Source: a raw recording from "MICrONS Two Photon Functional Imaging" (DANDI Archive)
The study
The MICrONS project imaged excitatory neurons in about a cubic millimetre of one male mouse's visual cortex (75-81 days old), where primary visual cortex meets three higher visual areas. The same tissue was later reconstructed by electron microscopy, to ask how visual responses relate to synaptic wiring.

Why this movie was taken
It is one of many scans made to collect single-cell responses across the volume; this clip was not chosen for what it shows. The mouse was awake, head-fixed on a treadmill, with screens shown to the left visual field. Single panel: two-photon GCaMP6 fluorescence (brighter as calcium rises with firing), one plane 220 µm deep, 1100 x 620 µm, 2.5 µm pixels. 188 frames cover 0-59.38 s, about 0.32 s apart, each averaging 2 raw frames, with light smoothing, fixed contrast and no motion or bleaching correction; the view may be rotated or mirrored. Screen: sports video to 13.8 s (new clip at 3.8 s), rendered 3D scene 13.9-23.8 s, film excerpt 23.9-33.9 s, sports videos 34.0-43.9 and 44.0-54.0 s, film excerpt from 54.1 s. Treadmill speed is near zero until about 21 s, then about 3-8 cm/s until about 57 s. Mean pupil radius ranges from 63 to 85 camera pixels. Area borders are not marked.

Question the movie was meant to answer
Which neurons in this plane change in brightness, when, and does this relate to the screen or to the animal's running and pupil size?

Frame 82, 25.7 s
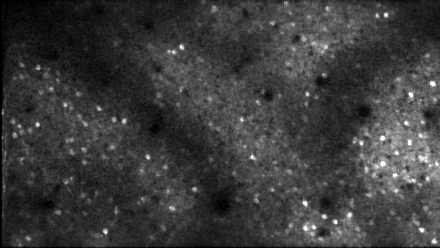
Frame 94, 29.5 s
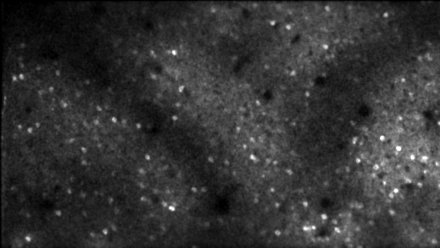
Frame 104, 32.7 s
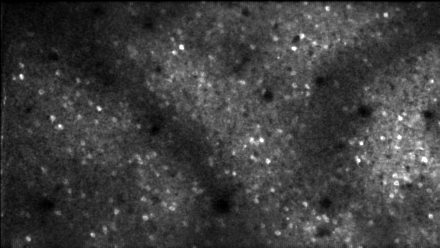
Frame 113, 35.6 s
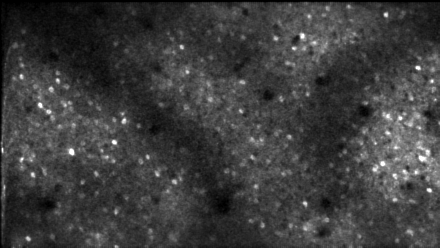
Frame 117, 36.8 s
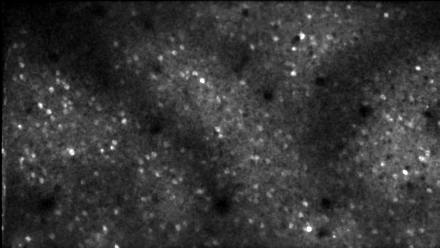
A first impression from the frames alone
A plane-wide set of neurons bright during the first film excerpt reappears about 27 s later, just before the second film starts. Seen: many of the same positions are bright at 25.4-30.5 s and again at 54.0-55.9 s. They include two cells one above the other in the middle of the patch, one near the patch's upper vessel, two at the bottom edge, one at the upper end of the central region and one just below the lower first shadow. Most are not prominent together in the intervening sheets, though some light singly (one patch cell at 35.6-37 s, another at 50.8-52.4 s). The notes treat the 53.7 s jump as new recruitment and do not report this match. Established: cortical ensembles can recur in evoked and spontaneous activity. Inference: a stored or connected ensemble may have been re-engaged. Because the return is visible before 54.1 s, shared film content cannot be the trigger unless the stimulus timing is slightly wrong. A returning focal plane is the main alternative.

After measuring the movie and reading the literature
Some film-time neurons light up again later
Of 33 visual-cortex cells that began to brighten in the last second and a half before a film clip started, 19 had also begun to brighten about 28 seconds earlier, around the start of another film clip (about 7 expected by chance), but the activity pattern as a whole did not return.

The tests that would decide the cause could not be run: matching the stimulus frames, eye position and fine running traces to the two moments, looking for the group elsewhere in the scan, and connectivity. What follows is what the pixels show.

The first reader's seven cells are real. All brighten at about 24-31 s and again at about 53-57 s, and most are quieter between. But they were picked because they match. Across 587 cells the plane-wide claim fails: pattern similarity between the two moments is near zero, and a lenient count of shared active cells is 28 against 28.2 expected.

A minority does recur. The clearest evidence is in when cells begin to brighten. Of 33 cells rising between 52.4 s and just before 54.0 s, 19 had also risen at 23.8-26.4 s, with 6.9 expected; counted through frame 171 it is 20 of 38. Searching all distant pairs of windows and correcting for that, p is about 0.01. The excess survives other neuropil corrections, removal of adjacent regions and most thresholds, but is weak (5 of 19, 2.0 expected, p 0.04) when only the largest rises are counted. Strong brightness gives the same picture over the whole second epoch, 22 of 76 against 13.5, but not in the last frames before the film (15 of 70 against 12.4, p 0.24).

The film is an unlikely trigger. Five of the seven named cells rise at 53.0-53.7 s and two earlier, and cells rising after the film starts show no excess (7 of 47, 9.8 expected). Stimulus timing looks sound to about one frame and was photodiode-aligned.

A returning focal plane is disfavoured, not excluded: dark structure does not single out the two epochs and rises are not matched by drops. Two-frame averaging blurs time by about 0.3 s but cannot make the same cells match 28 s apart (inference).

Our best account, inferred, is ordinary shared visual or movement-related drive, though running speed alone does not fit. One recurrence cannot show a stored ensemble. The same search finds nothing in two nearly still natural-clip scans or a stripe scan, and one match in a drifting-noise scan, where repeated directions are likely.

Recurring, partly changing ensembles in this layer and region are published (PMC8376248), as are sparse overlapping movie episodes (PMC8397750). What is left is one modest instance, worth checking in the full scan.

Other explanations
1. Intrinsic re-engagement of a connected or stored ensemble, about 12%. For: the rises precede the film and do not continue in the cells rising after it. Against: one recurrence, a minority of cells, screen active throughout, connectivity untested.

2. Chance plus post-hoc choice, about 20%. For: only one event; lenient and whole-pattern measures show nothing; pre-film brightness overlap is not significant and the largest rises give only p 0.04. Against: family-wise p about 0.01.

3. Returning focal plane, about 6%. For: no z registration or stack; running can move the brain axially (established knowledge). Against: dark structures correlate 0.89-0.92 between the epochs' blocks (0.90-0.92 with frames 170-177), no higher than frames 170-177 with other late blocks (0.90-0.93). Rises in frames 166-171 come with 0-4 drops a frame; traces jump and then decay over seconds.

4. Film onset with a clock error, about 7%. For: five of the seven named cells rise at 53.0-53.7 s, a lead of about 0.4-1.1 s. Against: population rises follow the 3.8 and 13.9 s boundaries at 4.1 and 14.0-14.6 s, although counts are raised before some boundaries too; the paper used a photodiode.

Could processing have made it? Averaging two frames and 0.6 px smoothing blur timing by about 0.3 s and cannot create matching cells 28 s apart (inference). Bleed from neighbours and double-counted cells were tested and do not explain it. One minute excerpted from a long scan does limit it: how often such matches occur is unknown.

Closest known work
PMC8376248 (passages opened), nearest: layer 2/3 visual-cortex ensembles recur in spontaneous and evoked activity with partly changing membership, tested against circular shifts. Same: cell type, region, method. Differs: many repetitions, gratings or a blank screen. Left as new: only one instance, during films, with rises before a clip boundary.

PMC8397750 (passages opened): sparse, overlapping episodes in natural movies; differs in repeating an identical movie.

PMC11981947 (passages opened): in this dataset, similarly tuned neurons connect preferentially; differs in studying tuning and wiring, not a recurrence event.

PMC11981939 (passages opened): source of the data; no such result found.

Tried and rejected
The first registration call failed on a library argument and was rewritten. Whole-pattern similarity with rate removed found nothing; without rate removal it was above its shift null (-0.005 against -0.149 +/- 0.019), an excess that the shared running state could give. Lenient overlap over the whole clip was at chance, though in excess with late-period shifts (14 against 6.9, p 0.01). Top-60 overlap by z was 3 (6.1 expected) over the whole clip. Raw-amplitude map correlation of 0.35 was not used, as cell brightness and the change of state at about 22 s inflate it. Pre-film brightness overlap was not significant. Speed as sole cause was rejected. The matched-drop and dark-structure tests disfavour a focal shift but do not exclude it.

